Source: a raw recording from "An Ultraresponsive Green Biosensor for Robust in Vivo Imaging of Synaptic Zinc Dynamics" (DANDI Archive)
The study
Many cortical synapses release zinc with glutamate. The authors express hpGRISZ, a genetically encoded green zinc sensor, in neurons of mouse auditory cortex and ask whether it can report sound-evoked synaptic zinc in vivo. The collection holds two-photon sound-train recordings and wide-field recordings before and after the zinc chelator ZX1 or control ACSF.

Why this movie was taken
One of several sound-train recordings without drug. Mouse GRISZ_05, field A, male SOM-cre, P73, right auditory cortex, AAV9.hsyn-hpGRISZ, 920 nm excitation. Left: fluorescence, brighter with extracellular zinc. Right: dF/F against each pixel's median over the clip, not a pre-sound baseline (mid-grey no change, white +23.7%, black -23.7%), smoothed 4 px, dim pixels damped. 100 ms broadband sounds at about 6 s (30 dB), 13 s (80), 20 s (70), 27 s (60), 34 s (50), 41 s (20) and 48 s (40). Mean of 10 repeats, so single-trial events are blurred; 5 Hz imaging, two frames averaged, about 0.4 s per frame, 0-55.51 s. Authors' motion-corrected movies; no further correction of motion or bleaching. Abrupt bright or dark patches or bands can be tissue movement, even at loud sounds. No scale; orientation may be rotated or mirrored.

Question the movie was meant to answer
Does hpGRISZ fluorescence change around the sounds, and if so when, where and at which sound levels?

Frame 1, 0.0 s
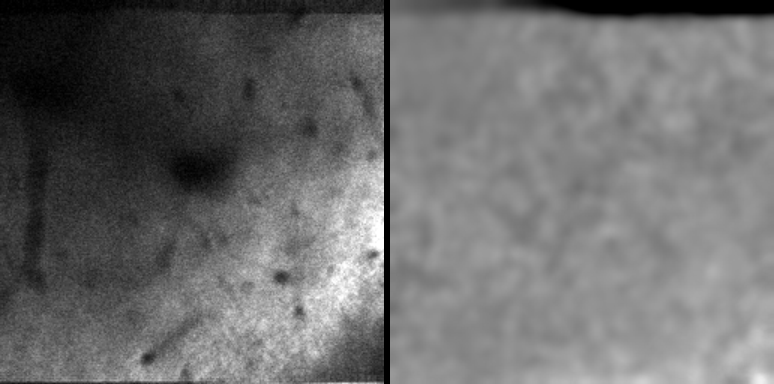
Neurons in this patch of auditory cortex display hpGRISZ, which reports zinc in the extracellular space around them. From other work, the transporter ZnT3 loads zinc into the glutamate vesicles of many cortical neurons; terminals release both when they fire, and zinc then tunes nearby receptors, including NMDA receptors, before it is cleared. The synapsin promoter drives the sensor in neurons generally, not only in SOM cells despite the SOM-cre line. The experiment asks whether brief sounds raise this zinc enough to see, and whether louder sounds, which usually recruit more input, raise it further.

The tissue is now in its pre-sound state, about 6 s before the 30 dB sound. Sensor fluorescence forms a fine, continuous haze, as expected of densely packed neurites, interrupted by unlabelled elongated and round profiles, probably blood vessels cut along or across their length and perhaps some cell bodies. Its uneven brightness probably reflects expression, depth or optical access more than zinc level. dF/F is nearly uniform and slightly above the clip median, with a brighter patch beside the strongly fluorescent region. No sound has occurred, so this offset is not evoked; slow bleaching, baseline drift or tissue position could explain it.

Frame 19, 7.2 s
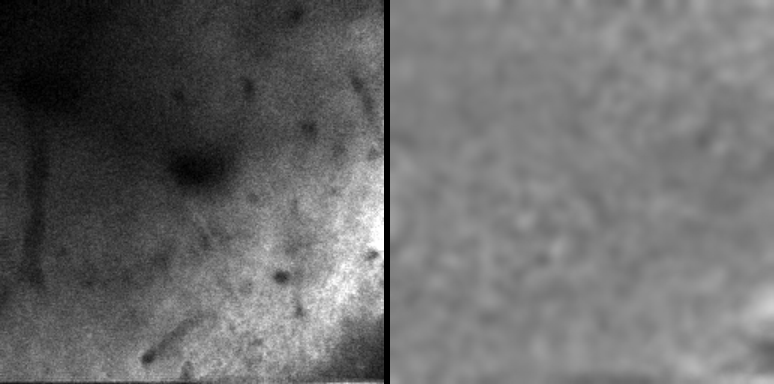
The cortex shows no clear zinc response to the quiet 30 dB sound. By 7.2 s, about a second after it, hpGRISZ fluorescence across the neuropil is no higher than before, and the vessels have not moved. A quiet 100 ms sound probably recruits few zinc-releasing terminals here, or their zinc is diluted and cleared before the sensor's average over many synapses rises; a brief or small signal could also be missed.

The tissue is already shifting before any sound. At the border where brightly labelled neuropil meets the dark corner, perhaps a large vessel or the edge of the labelled tissue, the signal is mostly dark from 1.2 to 2.4 s, peaks near 3.2 s, darkens, peaks again near 5.2 s and stays raised at 6.0 s. At both peaks the rest of the bright neuropil falls by about 3-4%, then at least partly recovers. Opposite, reversible changes on the two sides of a steep brightness edge fit tissue moving, not zinc being cleared. The neuropil's slower settling from about 4% above the clip median toward 1% began before the sound, so position, bleaching or baseline drift explains it better than zinc.

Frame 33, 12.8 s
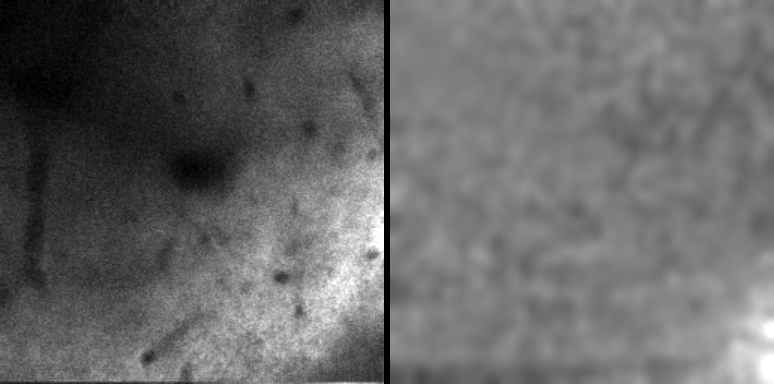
The neuropil still gives no zinc rise that can be tied to the 30 dB sound. Instead hpGRISZ fluorescence falls across the whole brighter tissue, from about 1% above the clip median near 7-8 s to about 4% below it at 10.0-10.4 s, then returns almost to the median by 12.8 s, just before the 80 dB sound. Because it recovers, bleaching alone cannot explain the dip. Axial tissue movement is a good candidate, since fine texture fades with it; slow baseline fluctuation or a blood-volume change could add to it, and a real fall in extracellular zinc cannot be separated from these here.

At the border with the dark corner, the signal jumps to the top of the scale at 8.0 s, two seconds after the sound, drops almost away at 8.4 s, returns at 8.8 s, shrinks by 10.0-10.4 s and returns again from 10.8 s. The first jump comes with a one-frame fall in the neuropil, like the pre-sound shifts. Zinc release should not hug one edge and wax and wane with no new sound, so labelled tissue shifting into the dark area is more likely. The neuropil is lowest when the border excess has shrunk, so this dip is not simply the same shift seen from its other side.

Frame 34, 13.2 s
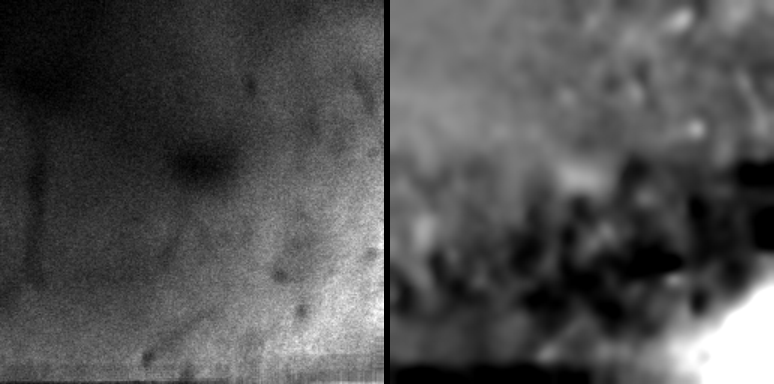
The 80 dB sound has probably startled the mouse, or made it twitch, and moved its brain; any zinc its cortex releases is hidden. From other work, sounds of 50-80 dB evoke startle-like movements in head-fixed mice within 50 ms [PMC9905016], and 80 dB tones trigger whisking, which comes with subtle whole-body twitches, in almost every trial [PMC13326863]. Either is fast enough for this first frame after the sound. Neuropil fills the previously dark corner, driving dF/F off the top of the scale, while the adjoining bright neuropil falls widely, by about 17% on average and in places to the bottom.

Zinc release could raise the sensor signal but would not move anatomy. Here several small unlabelled profiles, probably vessels, blur or fade, and some show as bright spots in dF/F because labelled neuropil now overlaps them. This suggests a sideways shift plus a focus change, probably different between repeats. Surviving the 10-repeat average means it was frequent, or very large in a few. The dark blocks along the frame edges also fit displacement. The dimmer neuropil changes less, but damping there prevents reading this as absence of zinc.

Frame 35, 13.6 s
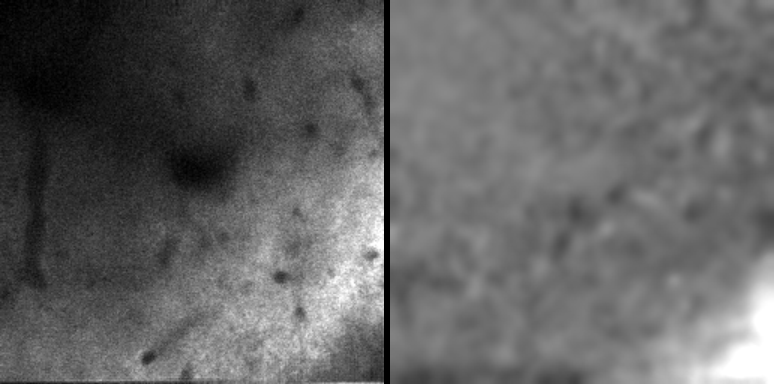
The brain has largely settled back within one frame, about 0.4 s, as expected if a brief startle or twitch moved it. The small unlabelled profiles, probably vessels, are sharp again, the dark corner has partly reopened, and the deep dF/F loss in the adjoining neuropil has gone. Anatomy and fluorescence recovering together strengthens the movement explanation; zinc clearance or sensor unbinding would not refocus vessels.

With most of the tissue back in place, the neuropil can be read again: much of the brighter half still sits about 2-4% below the clip median, lower than just before the sound, with no broad hpGRISZ rise. A large zinc signal lasting into this frame should have shown there, but a rise of a few percent could be cancelled by the leftover dimming, and a slower or already cleared one could be missed. The border with the dark corner stays off the top of the scale, so labelled tissue probably still sits slightly displaced over it, either in every repeat or because the mouse keeps moving in some.

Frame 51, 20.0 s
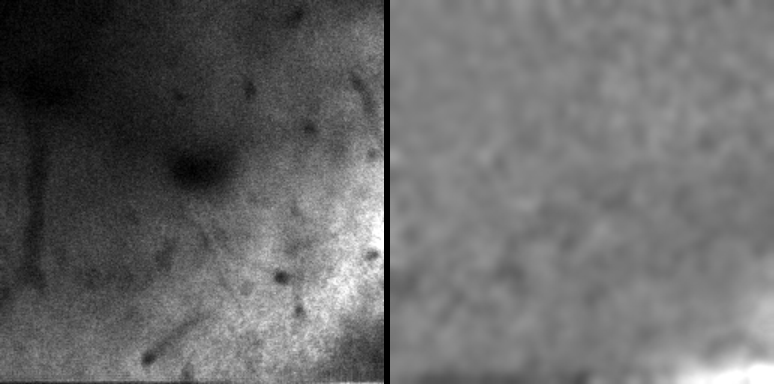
The cortex largely settles after the 80 dB sound and shows no delayed zinc response. Through 20.0 s, hpGRISZ fluorescence in the brighter neuropil climbs from about 2% below the clip median to near it by 16 s and then stays within about 2%, with no broad, lasting rise. This makes a slow zinc build-up of many percent unlikely; a change of a percent or two would be lost among these fluctuations, and a faster one could have been hidden by the movement.

Most of the displacement reversed within one frame, and fine light-dark mottling in the neuropil softens by about 15.6 s. The bright border patch shrinks unevenly to about 16-18 s, then strengthens again near 18.4 s as the neuropil dips by about 2%, and is still present at 20.0 s, mainly as a strip along the frame edge. The tissue therefore keeps shifting rather than simply relaxing, and since this border was already bright before the 80 dB sound, what remains need not be a consequence of that sound. Lingering zinc would not be confined to this border. The 70 dB sound is only just due, so this frame cannot yet show its effect.

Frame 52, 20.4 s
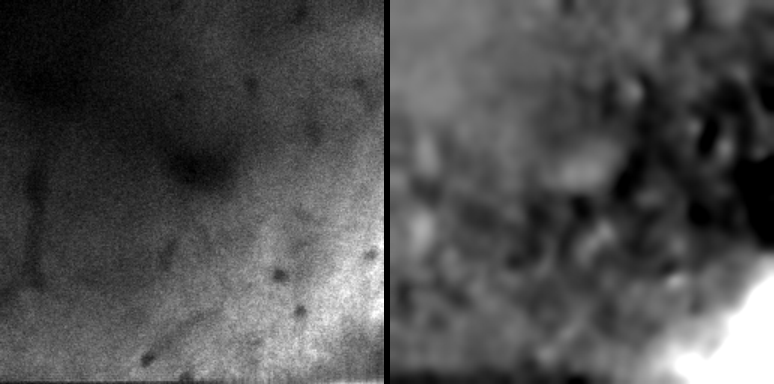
The 70 dB sound has probably startled the mouse again, and its moving brain masks whatever zinc the cortex releases. The reaction repeats the 80 dB one: in the first frame after the sound, labelled neuropil pushes into the dark corner and drives dF/F off the top of the scale, while much of the adjoining bright neuropil falls, in places to the bottom. Zinc release should raise hpGRISZ fluorescence, so this widespread fall is the wrong sign for it.

The probable vessels show the movement directly. Several blur or fade, the large unlabelled profile smears, and one small profile leaves a dark spot flanked by lighter ones in dF/F, as expected if it has moved off its usual place. Recurrence at a second loud level, but not at 30 dB, fits a startle-like reflex, which in other work grows with loudness and need not habituate fully over repeats. A small zinc rise beneath the movement remains possible.

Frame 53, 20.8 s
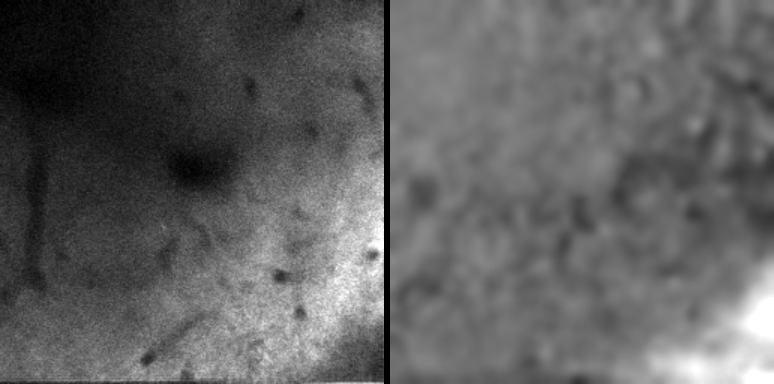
The brain springs back from most of the 70 dB reaction within one frame, as it did after 80 dB, and the neuropil it uncovers shows no broad zinc rise. The probable vessels regain sharp outlines, the dark corner partly reopens, and the deepest dF/F losses vanish. Such rapid recovery of anatomy and signal together again fits a brief twitch.

The return is incomplete. The small profile that left a dark spot with lighter flanks still does so in the same place, only fainter, and the bright neuropil stays about 5% below the clip median. Either the tissue remains slightly displaced or it is still displaced in only some of the averaged repeats. Left-over movement explains this better than falling zinc, which would not outline a vessel.

A very large hpGRISZ rise lasting about half a second should now show in the dimmer, steadier neuropil too, unless damping hides it; one of a few percent could be cancelled by the remaining dimming, and a faster one remains possible.

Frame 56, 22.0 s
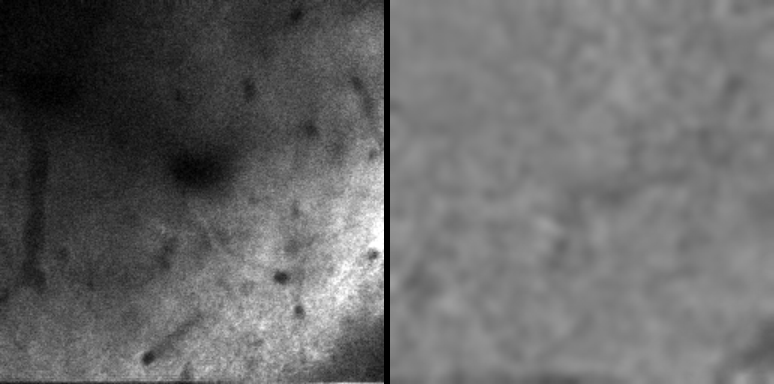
The brain finishes returning from the 70 dB movement, and the cortex still shows no clear zinc response about two seconds after the sound. At the border with the dark corner, the large dF/F excess shrinks at each step from 20.8 s and has gone by 22.0 s, leaving the corner slightly below the clip median. Labelled tissue has therefore probably withdrawn past its usual position. It also ends beyond where it sat before the sound: the border was bright both before the 80 dB sound and up to the 70 dB one, so this movement may have let the tissue settle into a different resting position rather than returning it to the old one.

The brighter neuropil meanwhile climbs from about 5% below the median to about the median. Alone, this could pass for a slow zinc rise, but it coincides with the border's fall and with the fading of the dark and light traces beside the small vessels, so tissue returning to place explains most of it. A zinc contribution of a percent or so cannot be excluded.

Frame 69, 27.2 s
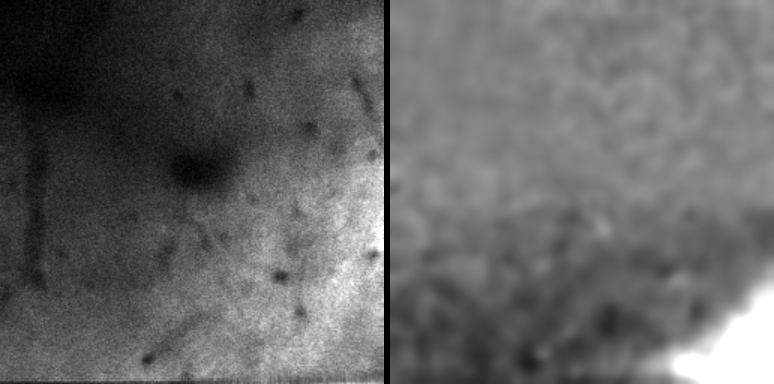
The 60 dB sound has probably set off another startle-like movement, caught as it begins. Labelled neuropil again fills the dark corner and drives dF/F off the top of the scale, while the brighter neuropil beside it falls, the wrong sign for zinc release. Dark spots appear at small probable vessels there, as expected if they have shifted. The rest of the tissue stays near the clip median with its vessels sharp, and the straight boundary between the two crosses anatomy. The microscope scans line by line, so the calm part was probably imaged before the brain moved; its flat signal therefore says nothing about zinc after this sound.

Before this, the cortex was quiet. From 22.0 to 26.4 s the neuropil stayed near the median, with no delayed zinc rise of many percent after 70 dB. Only the border wavered, brightening briefly at 23.6 s, so small movements continued. Movement now follows 60, 70 and 80 dB, but did not clearly follow 30 dB.

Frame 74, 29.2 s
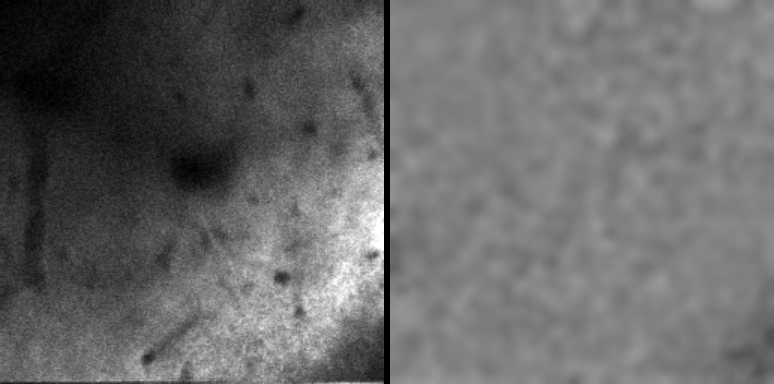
The brain completes its brief twitch after the 60 dB sound and settles, and the cortex shows no broad zinc rise. At 27.6 s the bright neuropil imaged early in the scan, calm at 27.2 s, falls by about 8% in dF/F, with dark and light spots at its small vessels, while the neuropil near the dark corner has largely recovered. This order supports the earlier reading that line scanning caught the movement midway; the main displacement probably lasted only a few tenths of a second.

The rest of the return is not smooth. The border excess shrinks at 27.6 s, swells again at 28.0 s with little change elsewhere, collapses by 28.4 s and turns slightly negative by 28.8-29.2 s, as after 70 dB, so labelled tissue shifts once more before again withdrawing a little past its usual position. Meanwhile the bright neuropil rises from about 2% below the median to about it, more likely repositioning than zinc release. A large hpGRISZ rise lasting into 28-29 s should be visible; a brief or percent-level one could still be hidden.

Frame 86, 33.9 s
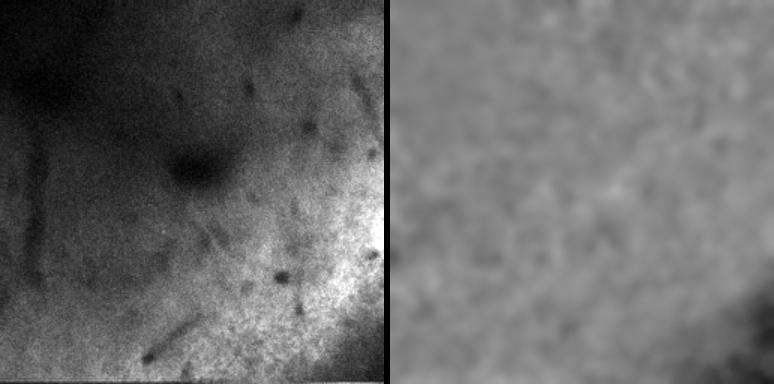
Between sounds, the cortex shows no delayed zinc response to the 60 dB sound up to about seven seconds after it. hpGRISZ fluorescence in the neuropil stays near the clip median, and the probable vessels remain sharp and in place. A slow zinc build-up of many percent is therefore unlikely, although a percent-level one could still be missed.

The tissue still shifts slightly at rest. The border with the dark corner brightens in spots at 30.8 s, darkens by 32.3 s, recovers at 33.1 s and darkens again at 33.9 s. The bright neuropil looks marginally higher when the border is dark, the reverse of the startle pattern, as expected if both follow tissue position, perhaps from posture or breathing. The border's negative swings after 70 and 60 dB may thus have been ordinary resting drift rather than part of the recovery.

The 50 dB sound is only just due, so this frame probably serves as its baseline.

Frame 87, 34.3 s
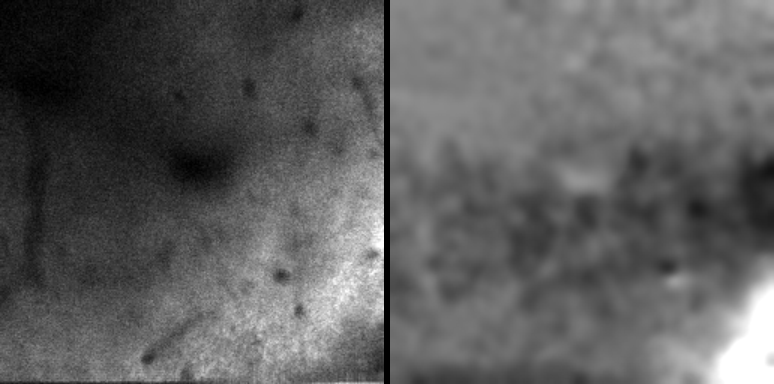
The 50 dB sound has probably also triggered a startle-like movement, so any zinc the cortex releases is again masked. Labelled neuropil covers the previously dark corner, driving dF/F off the top of the scale, while a broad band of neuropil falls by about 10%, the wrong sign for zinc release. The first-scanned third stays near the clip median above a straight boundary that cuts across anatomy, so it was probably imaged before the movement, as after 60 dB. dF/F falls most just past that boundary and only about 3% in the last-scanned neuropil, much of which is just as bright, so damping does not explain the difference; the twitch may already have been easing.

One small probable vessel leaves a dark spot with a light one on the side facing the corner, as if it had moved away from it. Sideways motion alone should then draw the dark area inward, so its filling probably also needs a change of focal depth. Movement now follows 50-80 dB; the calm third cannot exclude zinc release.

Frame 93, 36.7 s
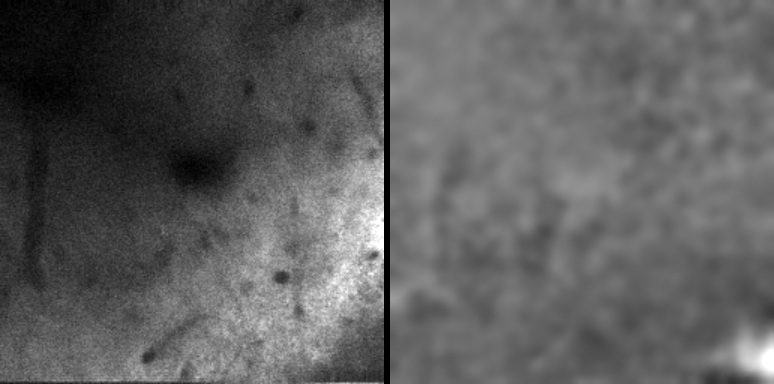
The mouse appears to move twice after the 50 dB sound, and a broad, slowly recovering dimming of the tissue follows, the reverse of a zinc rise. The dark-light pair at the small probable vessel fades by 35.1 s, so that sideways shift eases, but the neuropil does not recover: after a partial return at 34.7 s it is again about 9% below the clip median, now including neuropil calm at 34.3 s. At 35.5 s, about 1.5 s after the sound, it falls to about 11%, and the vessel pair returns in the same orientation. The tissue has therefore probably shifted again along a similar path, perhaps during a later body movement in some repeats.

By 35.9 s the pair and the border excess have almost gone, yet the neuropil is still about 8% low nearly everywhere, and at 36.7 s about 4-7% low. Sideways displacement alone cannot explain that. Fine texture fades with the brightness, so a lasting change of focal depth, perhaps large in a few repeats, is likely. The time course would also suit a blood-volume change, although in other work two-photon changes attributed to blood vessels are nearer 1% for an inert GFP [PMC12119086]. A zinc rise of several percent could be hidden beneath this dip. The border brightens again at 36.7 s, so the tissue is not yet still.

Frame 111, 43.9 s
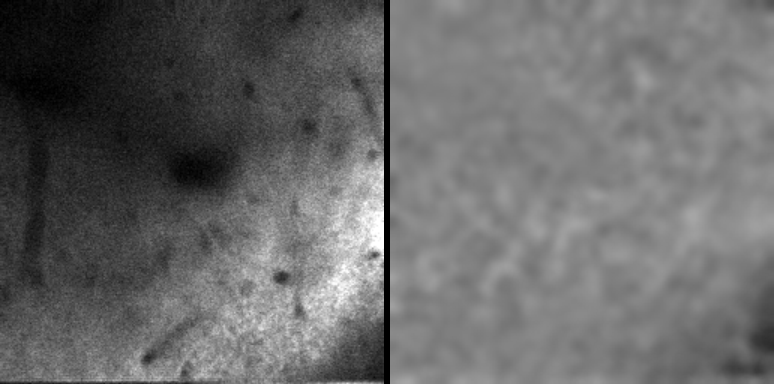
The cortex stays calm after the 20 dB sound and shows no clear zinc response. At 41.5 s, about half a second after it, the probable vessels are sharp and in place, and the neuropil lacks the dark-light traces that louder sounds left behind. A twitch confined to the first few tenths of a second could be missed. With little movement to mask it, a large, lasting hpGRISZ rise should show. The brighter neuropil only creeps from about 0.5% below the clip median just before the sound to about 1-1.5% above it by 43-44 s, with no step at the sound.

That creep continues the slow recovery from the 50 dB sound and goes with the border. The border brightens strongly again at 37.9 s, fades by 39.1 s, turns slightly dark by 40.3 s and darkens further by 43.9 s, while the neuropil climbs from about 2% below the median. Returning tissue therefore explains it better than the sound does, though a percent-level or briefer zinc signal remains possible. Movement thus follows 50-80 dB but not clearly 20 or 30 dB, consistent with a movement threshold between 30 and 50 dB.

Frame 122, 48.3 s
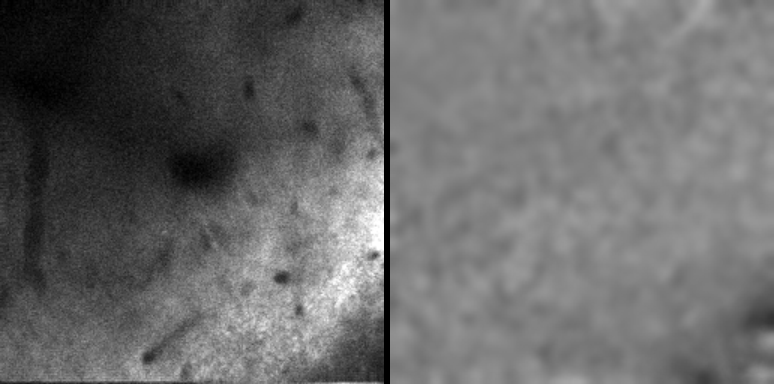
Between sounds, the cortex shows no delayed zinc response to the 20 dB sound. Through 47.5 s, hpGRISZ fluorescence in the neuropil stays near the clip median, with only flicker-sized variation, so a slow rise of many percent is unlikely.

The tissue keeps making small movements at rest. The border with the dark corner nears the median by 46.3 s, then darkens sharply within one frame, to the bottom of the scale in places, with no sound to trigger it. The nearby neuropil is at most slightly higher by 47.5 s, again more likely position than zinc.

At 48.3 s, about when the first effect of the 40 dB sound could appear, the border only partly recovers, with small light spots, as it did at 45.5 s without a sound. The probable vessels stay mostly sharp and the bright neuropil does not fall, unlike at 34.3 s after 50 dB. If the sound had already come, any startle is weak or late; the next frames must decide, and zinc release cannot yet be judged.

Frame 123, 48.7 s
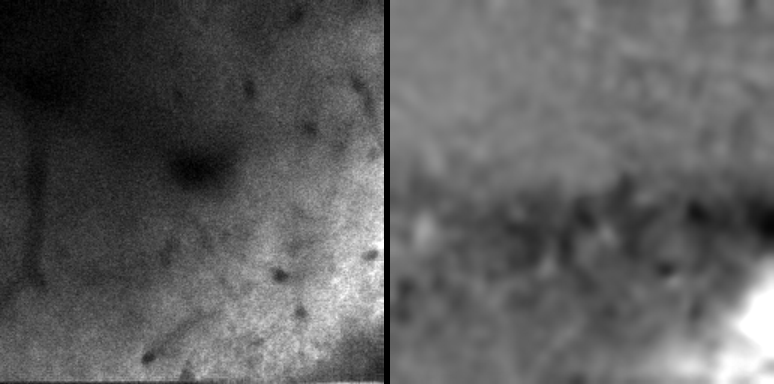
The 40 dB sound has probably made the mouse move too, so any zinc its cortex releases is masked. Labelled neuropil fills much of the dark corner, taking dF/F off the top of the scale, while the neuropil beyond a straight boundary falls by up to about 12%, the wrong sign for zinc release. A small probable vessel again leaves a dark spot with a light one on its corner-facing side, as after 50 dB, so the tissue probably shifts along a similar path. The first-scanned half changes much less and was probably imaged largely before the movement. It is not untouched, however: it lies 3-4% lower than at 48.3 s, so a smaller displacement may already have begun, or begun in some repeats. It cannot exclude zinc release; 48.3 s thus served as baseline.

The threshold I placed between 30 and 50 dB now narrows to between 30 and 40 dB, for this one recording. Such a soft sound need not cause a full startle. In other work, tones as soft as 50 dB trigger measurable whisker movements, and sound-triggered whisking comes with whole-body twitching and pupil dilation [PMC13326863], so an orienting or arousal-related twitch is plausible here.

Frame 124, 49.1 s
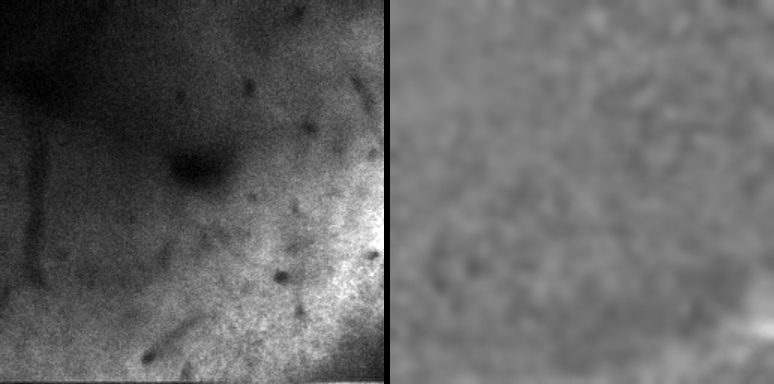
The brain springs back from most of the 40 dB movement within one frame, and the neuropil shows no broad zinc rise. The small probable vessels are sharp again, the dark-light pair has almost gone, and the deep dF/F losses have returned to within about 1-3% of the clip median. The dark corner has reopened, leaving only a modest border excess, with slightly dim neuropil beside it. Those opposite signs side by side fit a small leftover displacement, in all repeats or only some, better than zinc.

The first-scanned half shows no new fall, whereas after 60 dB it dropped steeply in the following frame. The main displacement was therefore probably over before that half was scanned again, perhaps lasting only 0.1-0.2 s, so it seems briefer than after 60 dB. Still, the bright neuropil in both halves sits about 3% lower than just before the sound, so the tissue is not fully back.

With most tissue in place, a large hpGRISZ rise lasting into this frame should show; one of a few percent, or already cleared, could be missed.

